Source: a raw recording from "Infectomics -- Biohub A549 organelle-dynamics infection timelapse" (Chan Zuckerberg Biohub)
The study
The archive collects live A549 human lung adenocarcinoma cells carrying fluorescent organelle reporters, filmed on the Mantis label-free and light-sheet microscope, uninfected or infected with Zika or Dengue virus. With this marker there are nine Zika fields (well B2) and nine uninfected fields (well A2); fields of one well can overlap, so they are not independent replicates.

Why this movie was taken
It is one Zika field (MOI 5, well B2) of a systematic collection, not chosen for what it shows. Top panel: fluorescence, green = TOMM20 (mitochondria), magenta = mCherry viral infection sensor. From general knowledge, not the record, such sensors are anchored in the endoplasmic reticulum and move to the nucleus if cut by viral protease. Bottom panel: label-free phase, same field, one plane. There are 55 frames, 30 min apart, from 3 to 30 h after infection (the start is taken from the archive's 'hours post perturbation'); 0.186 µm per pixel. Frames 8, 12, 19 and 43 are empty (black). Fluorescence is a projection that may miss part of the cell depth, shown at gamma 0.7 and fixed contrast; bright parts can saturate. Bleaching, drift and focus are uncorrected.

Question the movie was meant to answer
Do mitochondria, sensor signal and cell shape change over time after Zika virus is added, and if so when and in which cells?

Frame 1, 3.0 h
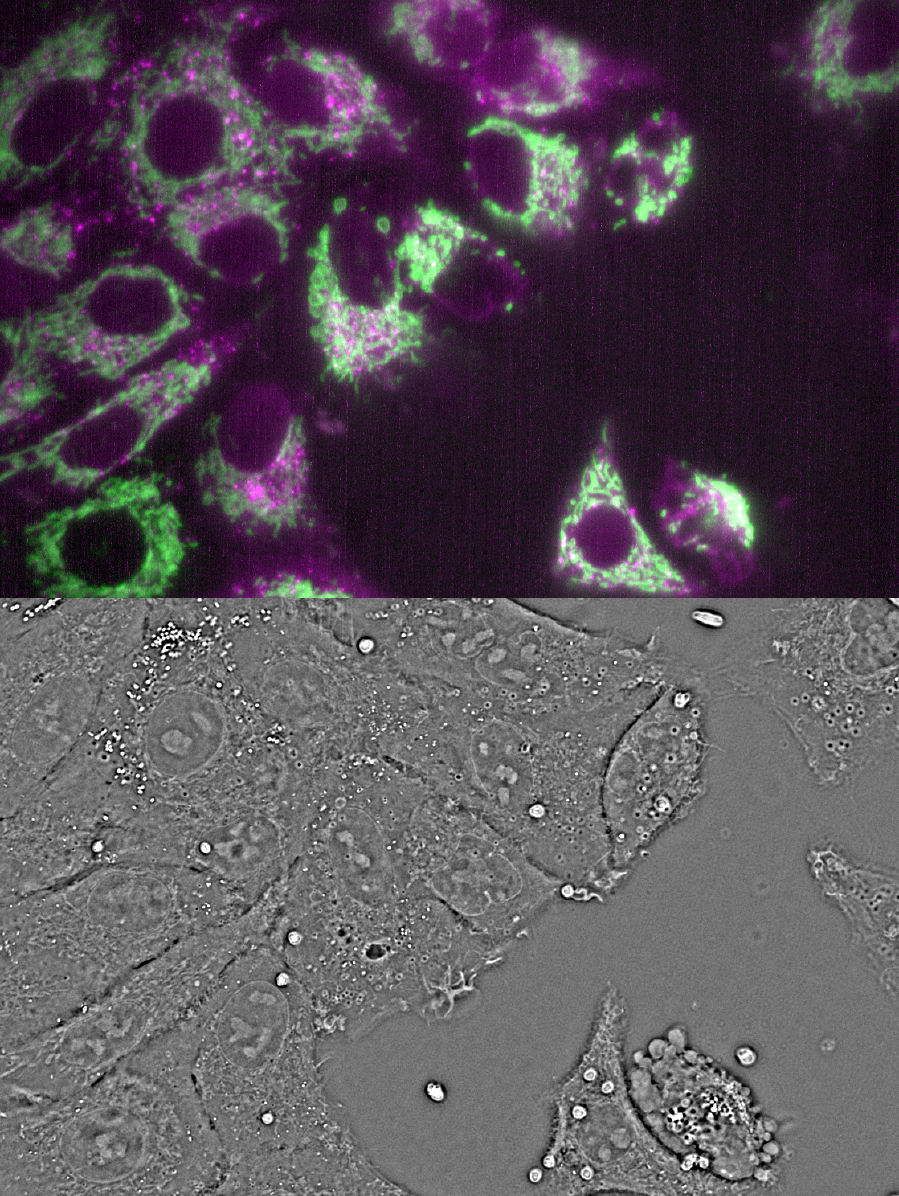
These A549 lung epithelial cells form a sheet with a free edge, and each keeps a mitochondrial network, marked by TOMM20 in the outer membrane, that constantly fuses, divides and moves along microtubules. Zika replicates on the neighbouring endoplasmic reticulum, where its NS2B-NS3 protease cuts the viral polyprotein; if the sensor works as such reporters usually do, that protease would also release mCherry into the nucleus. The experiment asks whether sensor relocation, mitochondrial remodelling and changes in cell shape follow infection, and in what order.

At 3 h, known flavivirus timing would put most infected cells at entry or early translation, so this is close to a baseline. Most cells within the sheet are spread, with intact nuclei, clear nucleoli and threadlike mitochondria around the nucleus. The baseline is uneven, though: several cells near the free edge carry thick, rounded or ring-shaped mitochondria, suggesting stress, and one isolated cell is already blebbing, probably too early for viral killing. Many nuclei already hold faint, diffuse mCherry, so infection must be judged by a rise within each cell. One TOMM20-bright cell has almost no mCherry in its cytoplasm or nucleus; it seems to carry little or no sensor and cannot report infection either way. The bright mCherry puncta are possibly lysosomes, where mCherry resists degradation.

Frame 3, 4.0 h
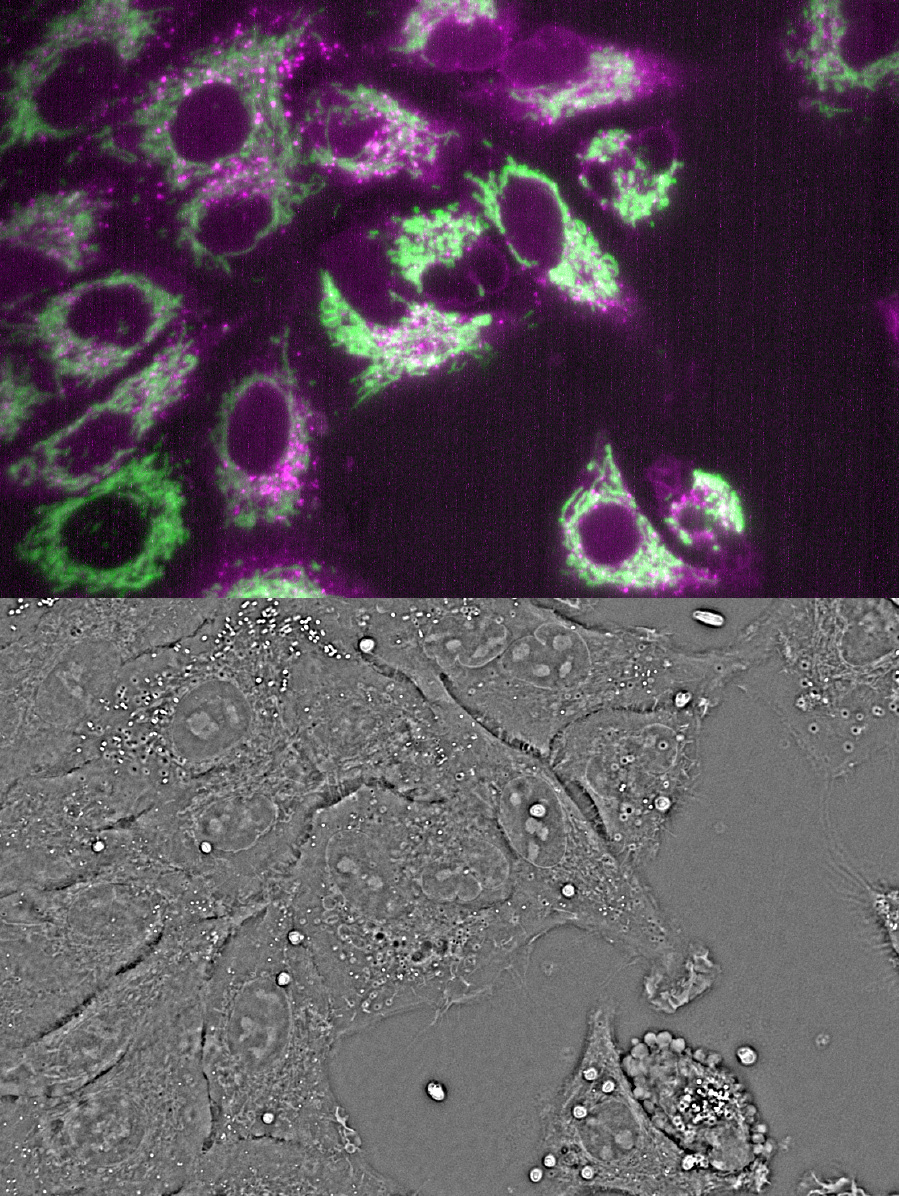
The cells at the free edge are migrating into the open space, behaviour that needs no viral explanation. One edge cell pushes out between its neighbours, sending a tapering process into the gap by 3.5 h that ends in a ruffled tip at 4.0 h. Its nucleus advances roughly its own width and narrows, with much of its TOMM20-labelled network packed on the leading side. Actin polymerisation probably drives the ruffle, while actomyosin and microtubule motors reposition the nucleus and organelles.

Mitochondrial shape is also changing within half an hour. In the neighbouring cell, the two isolated rings beside the nucleus become one and then none, though thick and ring-like mitochondria persist elsewhere in it, so individual rings are poor evidence of infection. The blebbing cell keeps redistributing its mitochondria, suggesting it is not yet inert.

No cell shows a convincing nuclear rise in mCherry, so there is no sensor evidence of protease activity yet.

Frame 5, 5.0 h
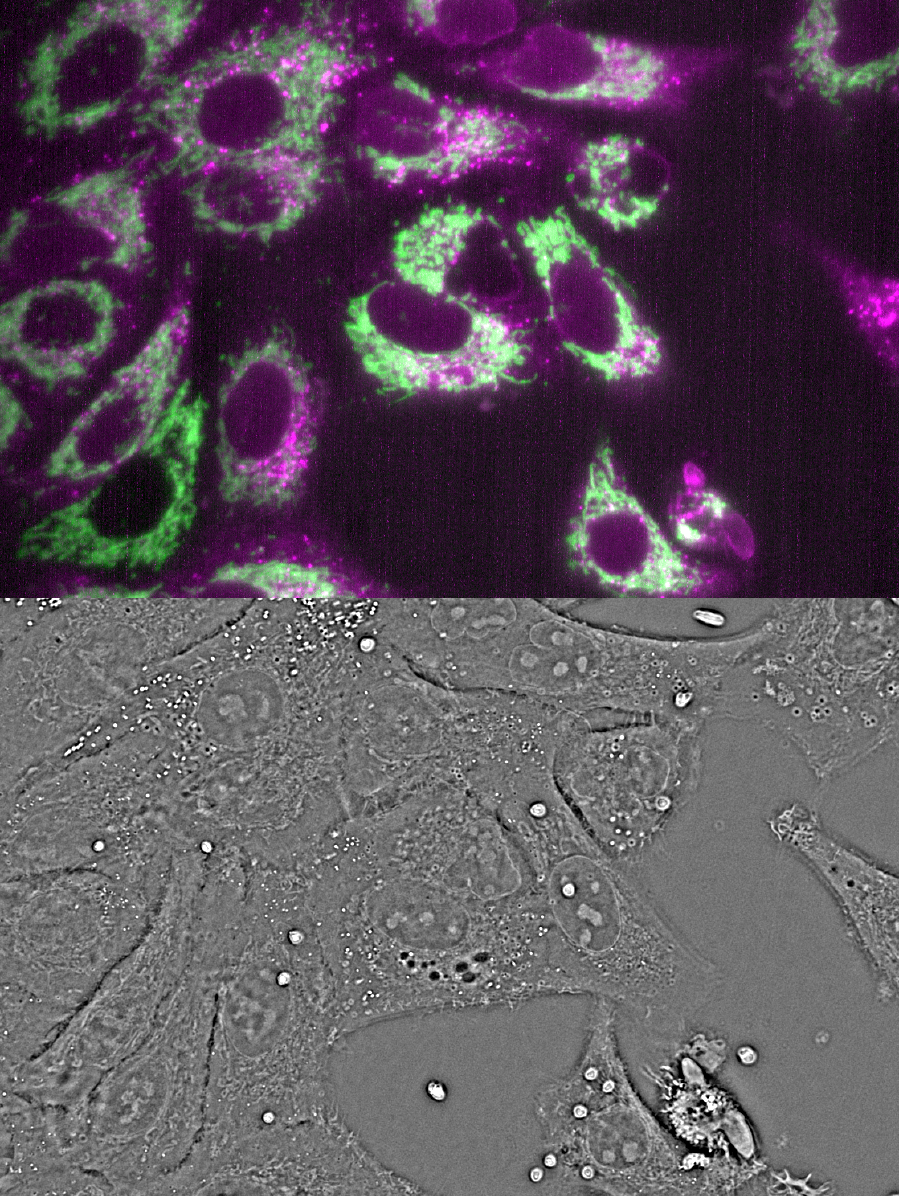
The isolated blebbing cell is now collapsing into what looks like apoptosis. By 4.5 h it has shrunk and lost its ring of blebs; by 5.0 h it is a condensed remnant with smooth lobes, its TOMM20-labelled mitochondria crushed into a few clumps. mCherry fills the lobes, but concentration by shrinkage explains that better than protease cleavage. Since this cell was already sick at 3 h, its death remains weak evidence for viral killing.

The edge cell keeps migrating: its trailing process retracts, its nucleus advances again, and its front flattens into a broad lamella. Its mitochondria now also sit behind the nucleus, so their forward bias was temporary.

The neighbouring large cell shows a row of dark, probably fluid-filled vacuoles beside its mitochondria. A few were present at 3 h; more are visible at 4.5 and 5.0 h, but the largest one at 4.5 h has given way to several smaller ones by 5.0 h, so they are being reshuffled rather than steadily swelling. Macropinosome or endosome traffic is plausible; ER swelling from Zika is known but usually later. An mCherry-bright cell crawls into view, already bright on arrival. No followed nucleus shows a convincing mCherry rise.

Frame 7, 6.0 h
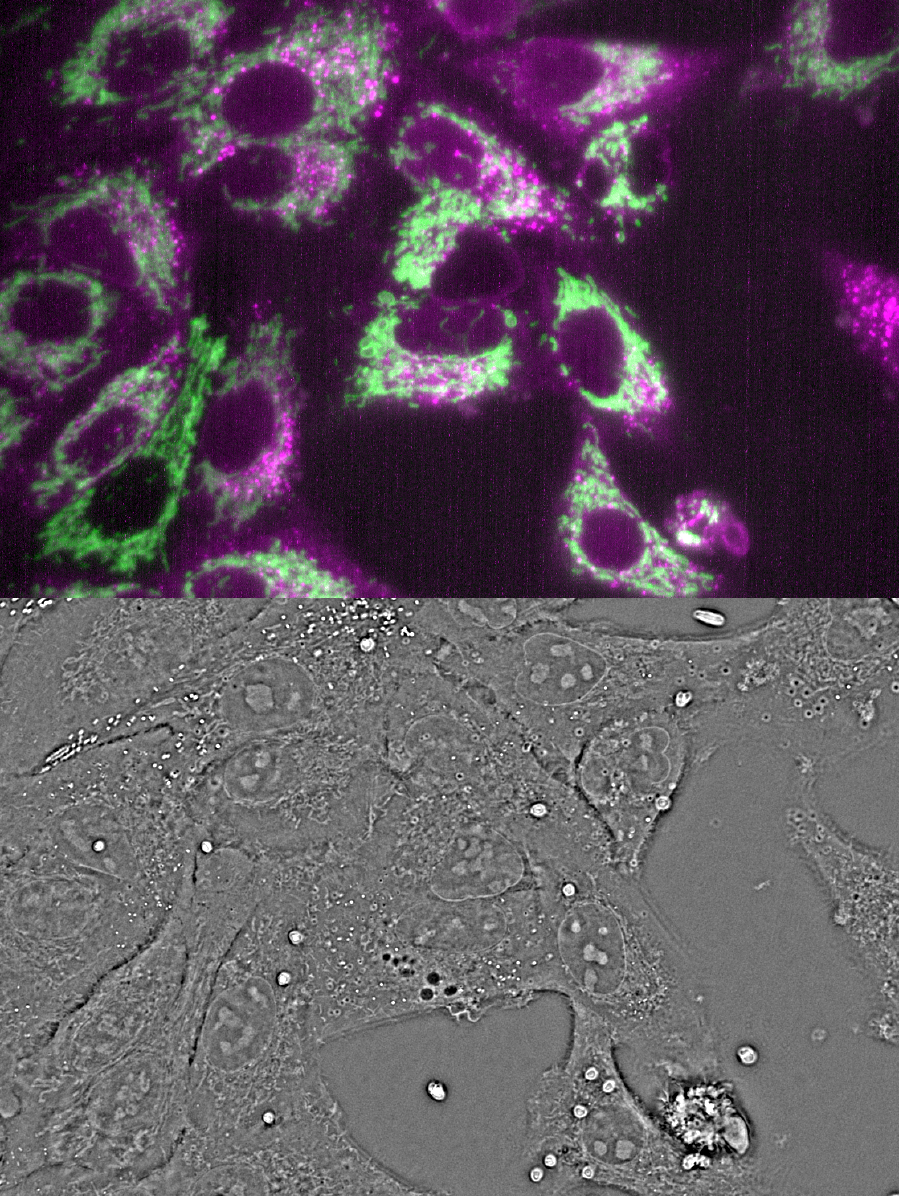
The cells are still reshaping and moving, with no sign yet that the viral protease is acting. A TOMM20-bright, sensor-dark cell inside the sheet extends a process between its neighbours over the hour, and its mitochondria fill the new arm, probably carried along microtubules. Its nucleus stays dark. In a central cell with a dim nucleus, a thin mCherry rim still outlines the nuclear envelope, as expected for uncut, ER-anchored sensor. No followed nucleus shows a convincing rise.

The vacuolated cell's vacuoles become rounder and more separate without clear further growth, which argues against runaway swelling. Its mitochondria shift from a crescent beside the nucleus to a block, with a few threads over or under the nucleus and rings persisting at the edges. This looks like remodelling, not network collapse.

A rounded cell at the free edge narrows to a pointed tail as its mitochondria regroup, so shape change alone does not mark infection. The dying cell compacts further, its protruding upper lobe gone, which supports apoptosis.

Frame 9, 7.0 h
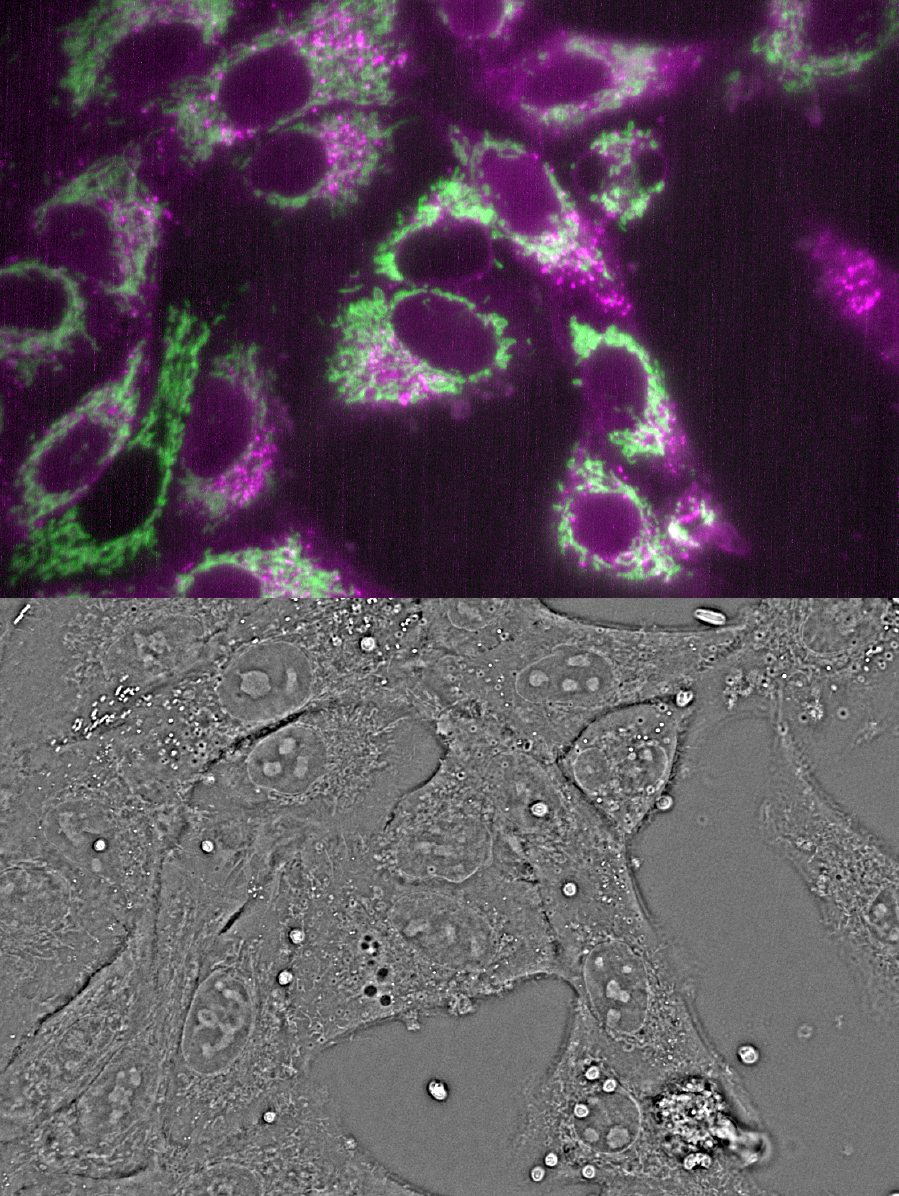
The sheet is loosening as cells migrate past one another, and organelles redistribute with them, most plausibly through ordinary motility. In the cell above the central pair, the nucleus advances more than half its length toward the free edge while the rear draws in, leaving a smooth concave space. That space may be a true gap or a thin lamella of the cell behind it.

The vacuolated cell's mitochondria shift from a block to one side, with a thin belt around the nucleus. Its vacuoles move the same way without enlarging, probably as part of a general cytoplasmic rearrangement, and this further weakens the case for progressive swelling. The neighbouring dim cell's mitochondria also extend around its nucleus. At the free edge, the tailed cell pulls in its process and rounds, so that shape was reversible.

The advancing nucleus shows even mCherry, but mitochondria and focus hid it earlier, so cleavage is not established. A better-followed nucleus gives the first hint of a rise: the round nucleus of the cell beside the apoptotic remnant, flat from 3 to 6 h, is about a sixth brighter, while the vacuolated cell's nucleus is not. The dim cell's nucleus remains dark with a faint rim.

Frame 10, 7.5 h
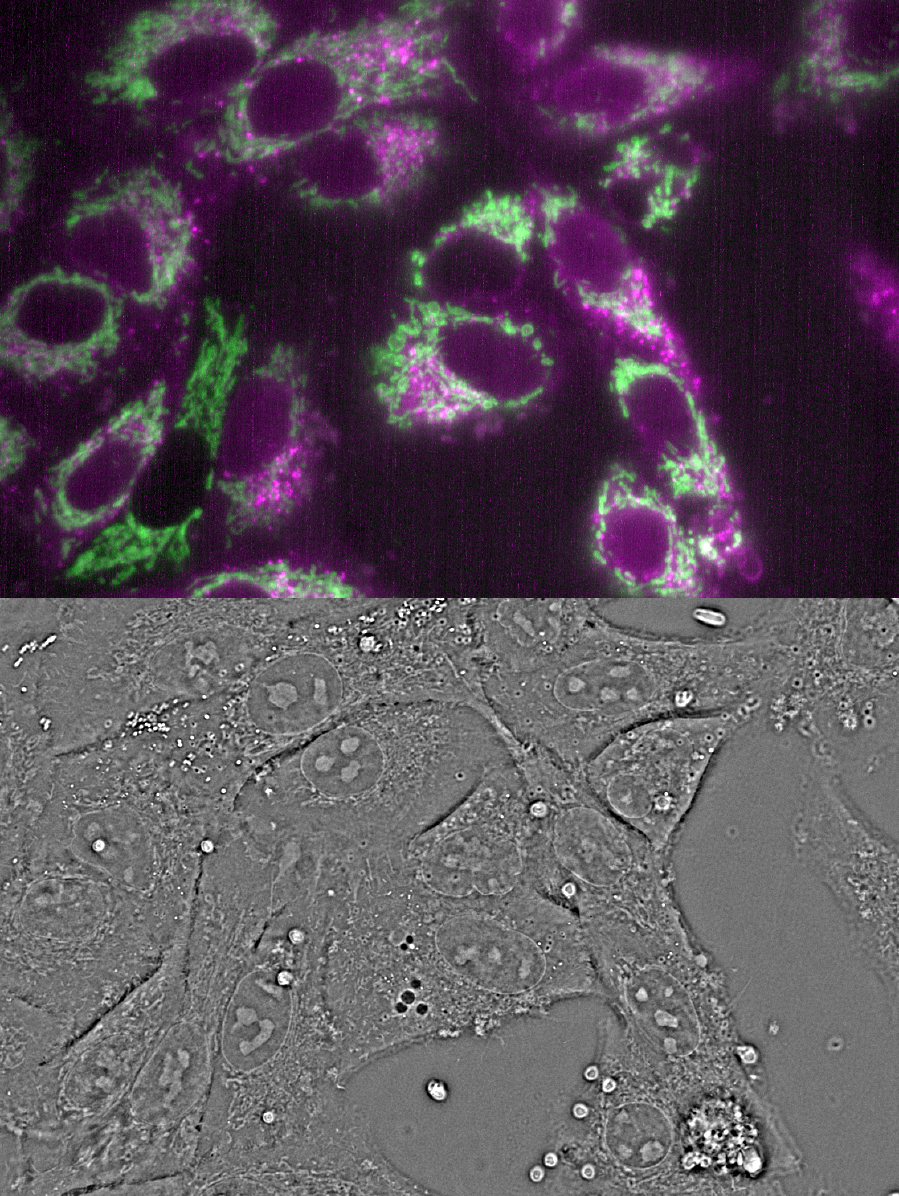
The vacuolated cell now has more swollen-looking, ring-shaped mitochondria, while the network beside its nucleus breaks up. Its thin TOMM20 belt becomes beads and short pieces, with rings on both sides of the nucleus. Fission and swelling could do this, but rings have come and gone here before and a sharper focal plane would reveal more of them, so it is not yet a viral effect. Its vacuoles keep about the same size and place beside the nucleus, which argues against worsening osmotic failure.

Almost all cells shift together, so only their movement relative to neighbours is informative. By that measure, the migrating cell's nucleus continues toward the free edge. Behind it, the sheet opens further, leaving a thin strand that is probably a stretched tail or adhesion. The rounded edge cell re-spreads into a taut triangle, so its rounding was not the start of death.

The round-nucleus edge cell's nuclear mCherry edges up again, to about a quarter above its 3 to 6 h level, while the vacuolated cell's nucleus stays near baseline. A rise confined to one cell fits early cleavage better than a change in focus, though it is still small. The migrating nucleus shows no clear rise.

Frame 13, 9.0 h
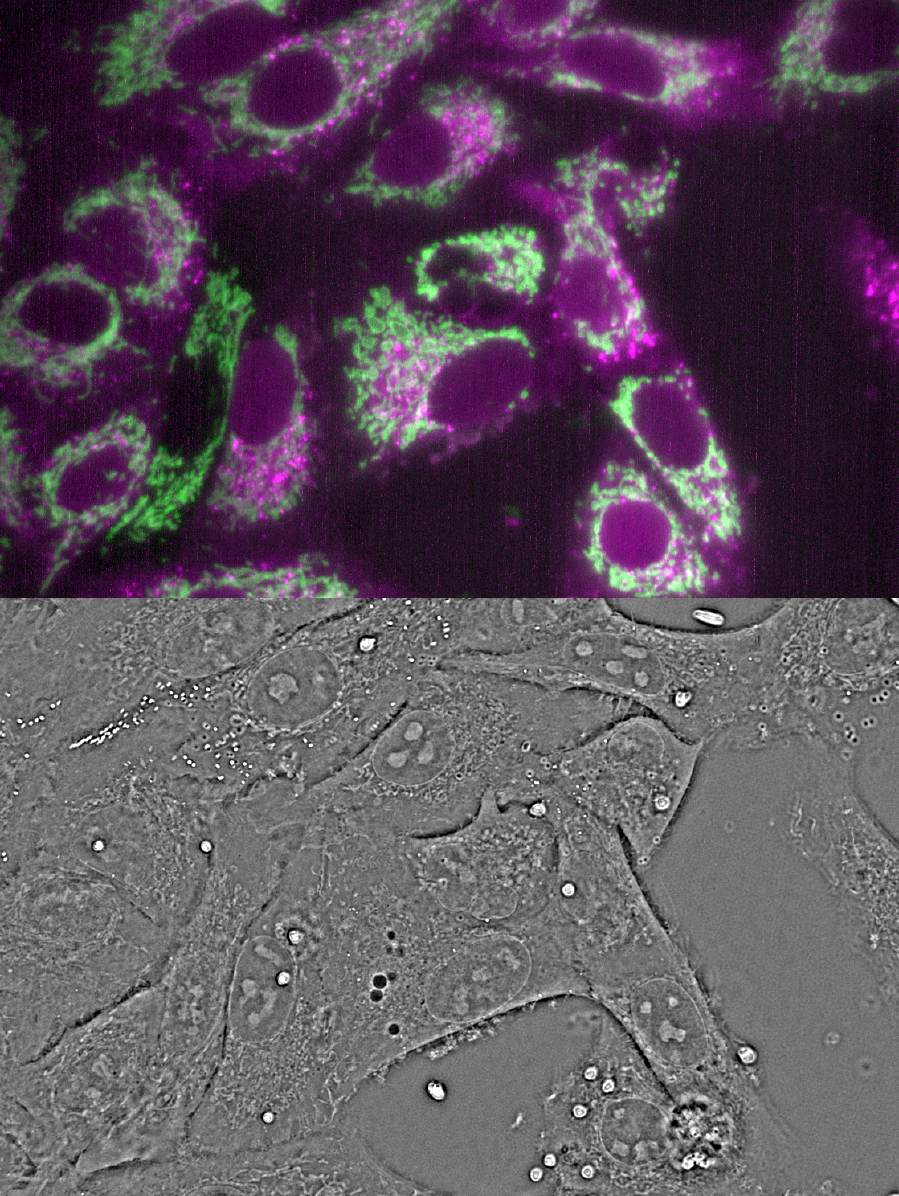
The sheet is closing up by cell movement, not falling apart. The cell behind the smooth concave space slides its nucleus forward, and granular cytoplasm fills much of that area by 9.0 h, which favours my earlier alternative of a thin lamella over a true gap. The sensor-dark cell's nucleus moves into the arm it extended by 6 h, pushing mitochondria into a thin strip alongside, as expected when motors or actomyosin pull a nucleus into a process.

In the vacuolated cell, the mitochondrial cluster fans out away from the nucleus, with many rings persisting, while vacuoles spread apart without clear swelling. Its dim neighbour draws in, and beaded mitochondria now partly cover its nucleus, possibly early stress or just retraction.

The apoptotic remnant persists as a compact body but its bright TOMM20 and mCherry clump disappears, probably through leakage or breakdown.

The round-nucleus edge cell now shows a clear nuclear mCherry rise, to about 1.8 times its 3 to 6 h level, the fourth successive measurable increase. The vacuolated cell gains only slightly. Because the two nuclei diverge in the same frames, focus cannot explain the difference; protease cleavage is likely in the edge cell, with rising sensor expression still possible.

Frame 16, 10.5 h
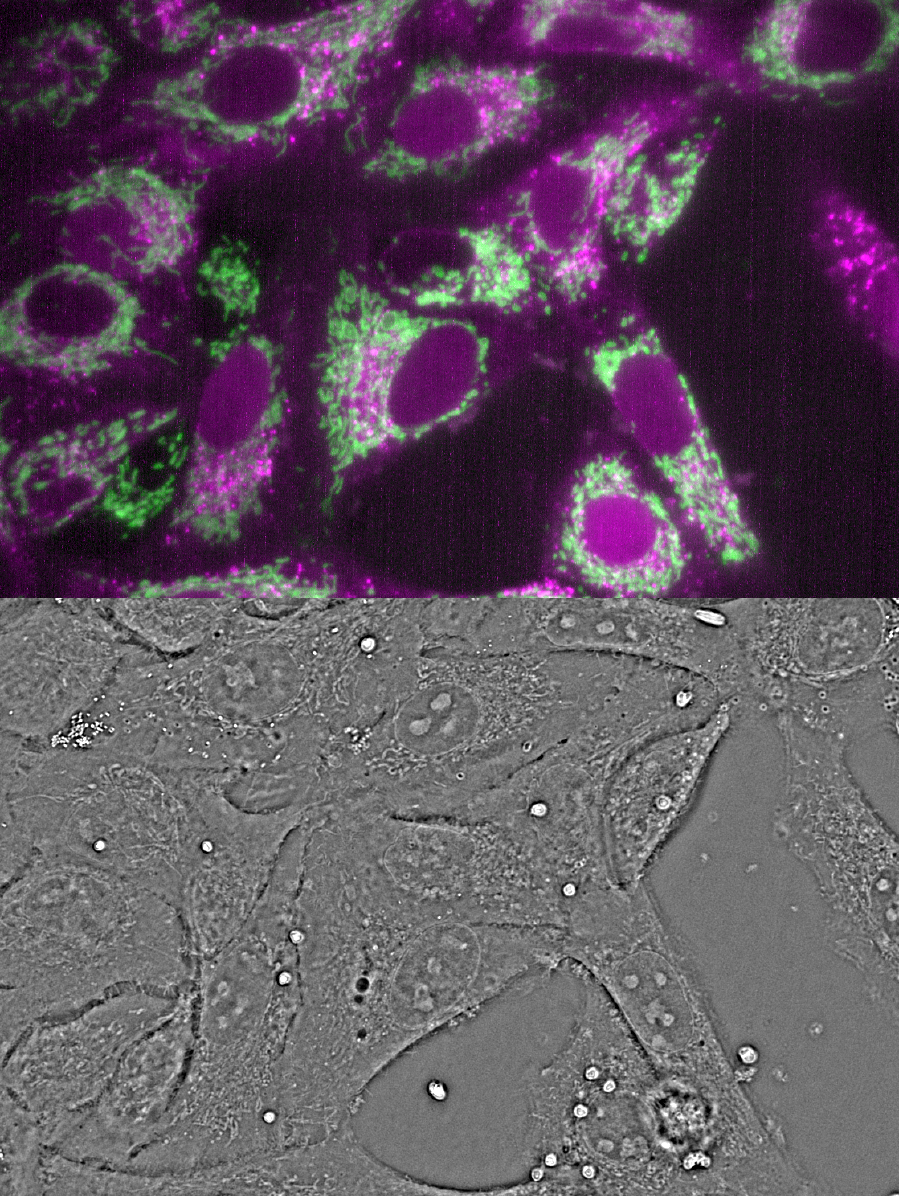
The sensor-dark cell inside the sheet has divided. It thickens and rounds by 9.5 h while its TOMM20-labelled mitochondria scatter into short pieces, becomes a pair of rounded daughters by 10.0 h, and is flattening as two separate cells at 10.5 h. Fragmentation at mitosis is a known way of sharing mitochondria between daughters, so here it needs no viral explanation. The division shows this cell is still cycling, not that it is uninfected.

The round-nucleus edge cell is now the strongest candidate for viral protease activity. Its nuclear mCherry keeps rising and stands out from its neighbours, while its mitochondria still ring the nucleus without collapsing. Cleavage is likely, though rising sensor expression could contribute. The vacuolated cell's nucleus is only slightly brighter, and fewer vacuoles remain visible, by fusion, shrinkage or loss of focus.

Its dim neighbour gathers swollen, fragmented mitochondria to one side of a nucleus still dark inside an mCherry rim, so mitochondrial stress there comes without sensor evidence of infection.

